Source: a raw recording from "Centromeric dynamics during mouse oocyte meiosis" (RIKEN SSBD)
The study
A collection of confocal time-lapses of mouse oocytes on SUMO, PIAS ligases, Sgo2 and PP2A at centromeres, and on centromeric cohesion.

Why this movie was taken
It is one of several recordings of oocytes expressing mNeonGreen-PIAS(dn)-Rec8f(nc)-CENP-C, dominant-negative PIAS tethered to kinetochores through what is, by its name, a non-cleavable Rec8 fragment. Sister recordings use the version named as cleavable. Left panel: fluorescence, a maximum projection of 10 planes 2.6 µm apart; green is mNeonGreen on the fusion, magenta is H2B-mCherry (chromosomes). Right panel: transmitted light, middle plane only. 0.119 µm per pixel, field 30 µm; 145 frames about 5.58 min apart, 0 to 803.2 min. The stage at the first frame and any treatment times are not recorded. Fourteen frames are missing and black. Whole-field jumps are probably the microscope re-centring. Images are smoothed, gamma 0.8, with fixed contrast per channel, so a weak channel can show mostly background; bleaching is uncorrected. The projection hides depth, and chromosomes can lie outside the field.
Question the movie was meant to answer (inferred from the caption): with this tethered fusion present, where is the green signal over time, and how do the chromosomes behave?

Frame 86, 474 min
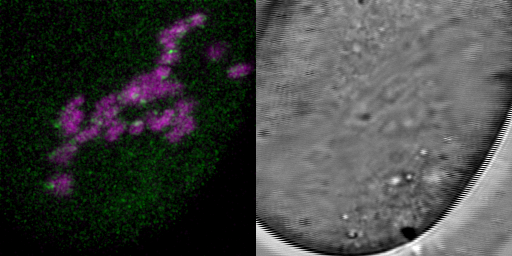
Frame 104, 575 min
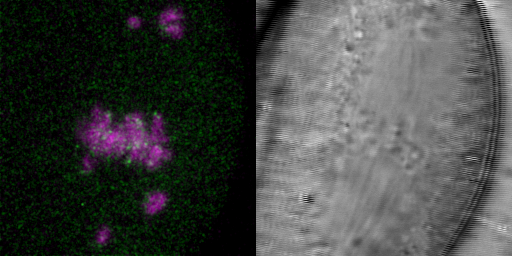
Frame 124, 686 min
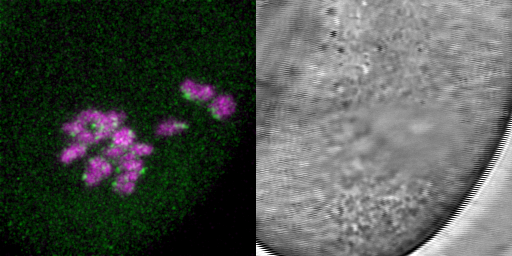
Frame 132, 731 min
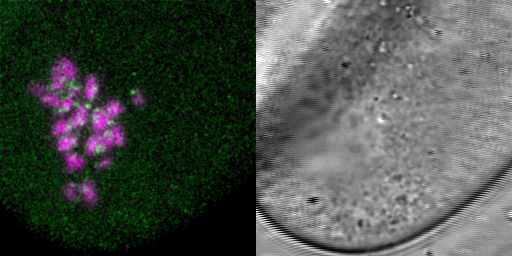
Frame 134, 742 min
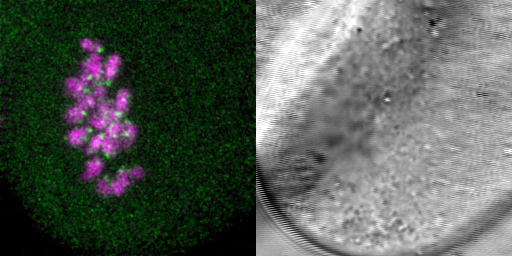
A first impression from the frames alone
Meiosis II chromosomes form plates but never hold them, and some bodies always stay outside. Seen in frames: chromosomes gather into a small plate at 491-502 min, open at about 530 min, tighten at 569-591 and 647 min, open at 686-714 min, form a band at 742 min, shed bodies at 753-775 min and close into a ring at 803 min, with outliers throughout. From the summary: the fraction of H2B-mCherry signal outside the main group was higher in three non-cleavable oocytes (19, 31 and 15%) than in two cleavable ones (about 0 and 5%). Known: intact sister pairs normally biorient and wait stably at metaphase II. Inference: keeping dominant-negative PIAS at centromeres past anaphase I may disturb kinetochore attachment, error correction or centromeric cohesion in meiosis II, even though meiosis I separation goes ahead. The near-symmetric division is a competing cause, because it changes cell volume and inherited spindle material.

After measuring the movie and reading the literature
Stray chromosomes in meiosis II with PIAS blocked
In three of three scoreable mouse eggs carrying a SUMO-ligase blocker meant to stay on centromeres, some chromosomes sat outside the second-division group, against almost none in two eggs with the releasable version; the cause, probably weakened links between sister chromosomes, was not tested.

The test that would decide the cause cannot be run here: there is no cohesin stain, chromosome spread or PIAS-free tether. What follows separates what is seen from what is inferred.

After homologues part in meiosis I, each chromosome should still be two sisters joined at the centromere, a link that lets them be pulled from both poles and wait on a meiosis II plate. This oocyte carries a dominant-negative PIAS intended to remain at centromeres, because its Rec8 linker is, by name, non-cleavable.

Seen: after anaphase I (frame 68), chromosomes regroup and then spread along the spindle, leaving stragglers on both sides. On average 17% of H2B lies outside the main group, above 5% in 85% of 48 frames. All three scoreable non-cleavable oocytes show this (17, 17, 10%) and neither of two cleavable ones does (0.5, 1.3%). The strictest segmentation narrows the gap (cleavable 4-9%), and three against two is only suggestive. A fourth non-cleavable movie had lost its chromosomes.

Narrowed: 'never hold a plate' is too strong. The group loosens at frames 93-99, then stays compact for 112 min (frames 101-121) despite stragglers. By this compactness measure the oocyte is no worse than the two cleavable ones. The opening at 686-714 min coincides with the spindle zone turning from elongated to round, so projection probably produces it, and perhaps the final ring too. 'Always outside' fails clearly in only three frames, where axial stragglers may simply be hidden. Projection cannot invent the distant stragglers.

Inferred: weakened sister cohesion is the best explanation. In the two companion oocytes bodies tend to be smaller and more numerous than in cleavable cells, and scatter grows with time. Against it, ranges overlap, counts never approach 40, outlier brightness does not discriminate, and the present oocyte has cleavable-like counts with declining scatter. Faulty attachment of joined sisters therefore stays open for this cell. A near-symmetric division is an unlikely group-wide cause, since a similar cleft appears in a cleavable movie, but cell volumes could not be measured.

Known: the presumed source, Ding et al. 2018, was not found in the open library. The nearest paper opened, PMC12436617, cites it for PIAS and SUMO maintaining pericentromeric cohesin after anaphase I and explains why unlinked sisters cannot biorient. Misalignment accompanied by sister separation is known in aged eggs (PMC5454377). What remains is a live description of stragglers in three oocytes, an expected result of a published mechanism.

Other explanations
1. Faulty attachment or error correction with sisters still joined: about 20% for the group, about 35% in main. For: dyad-like counts in main. Against: does not explain smaller, more numerous bodies in L12 and L1. Needed test: spreads and cold-stable microtubules; cannot be run.
2. Tether bulk or Rec8 fragment, independent of PIAS: about 10%. Needs a PIAS-free non-cleavable tether; not among the listed movies.
3. Near-symmetric meiosis I: under 10% for the group difference. A cleft with chromosomes on both sides is also seen in L24, frames 71-73. Cell volumes cannot be measured in a 30 µm field, so this is not excluded.
4. Expression level or oocyte-to-oocyte variation: not excluded with 3 against 2 and per-movie contrast.
5. Projection and spindle rotation: likely source of the 686-714 min opening and possibly of the 803 min ring; cannot create outliers several µm away but can hide them.
6. Slow prometaphase II: possible in main (scatter falls), unlikely in L12 and L1 (scatter rises).
7. Other-daughter chromosomes: removed by the cytoplasm filter (it mattered in L18).

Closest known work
Nearest opened: PMC12436617. Same: mouse oocytes; losing pericentromeric cohesin at the meiosis I-II transition gives single sister chromatids, and unlinked sisters cannot form bipolar tension-bearing attachments; cites Ding et al. 2018 for PIAS/SUMO. Differs: perturbs separase control, scored on spreads. Left as new: only the live description of stragglers in 3 oocytes, possibly already in Ding et al.
Ding et al. 2018: no PMC id found, not opened.
PMC5454377 (opened): misalignment in 45% of aged vs 15% of young metaphase II eggs, alongside premature sister separation; ageing, fixed cells.
PMC8013787 (opened): arrested metaphase II spreads show 20 dyads; reference count only.
PMC11496499 (opened): Aurora-B SUMO-site mutants misalign chromosomes in mouse oocytes; different target.
PMC8094117 (abstract only): yeast Siz1/2 SUMOylation of shugoshin stabilises biorientation; supports rival 1 in yeast mitosis.
PMC8629431, PMC7617652 (opened): cohesin-protection background; nothing on PIAS in the passages returned.

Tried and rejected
Main-group thickness as plate stability: does not separate groups and depends on spindle orientation. My earlier statement of a plate held for close to 3 h was too long: loosening at frames 93-99 breaks it, leaving 112 min at a 2.0 µm limit. My earlier 'six frames almost nothing detached' depended on linking gap; only three hold at every gap. Green puncta per body and H2B per body as chromatid typing: noisy, not discriminating. Unfiltered outside fraction: inflated L18 to 0.20-0.34 at frames 103-113 through the other daughter.

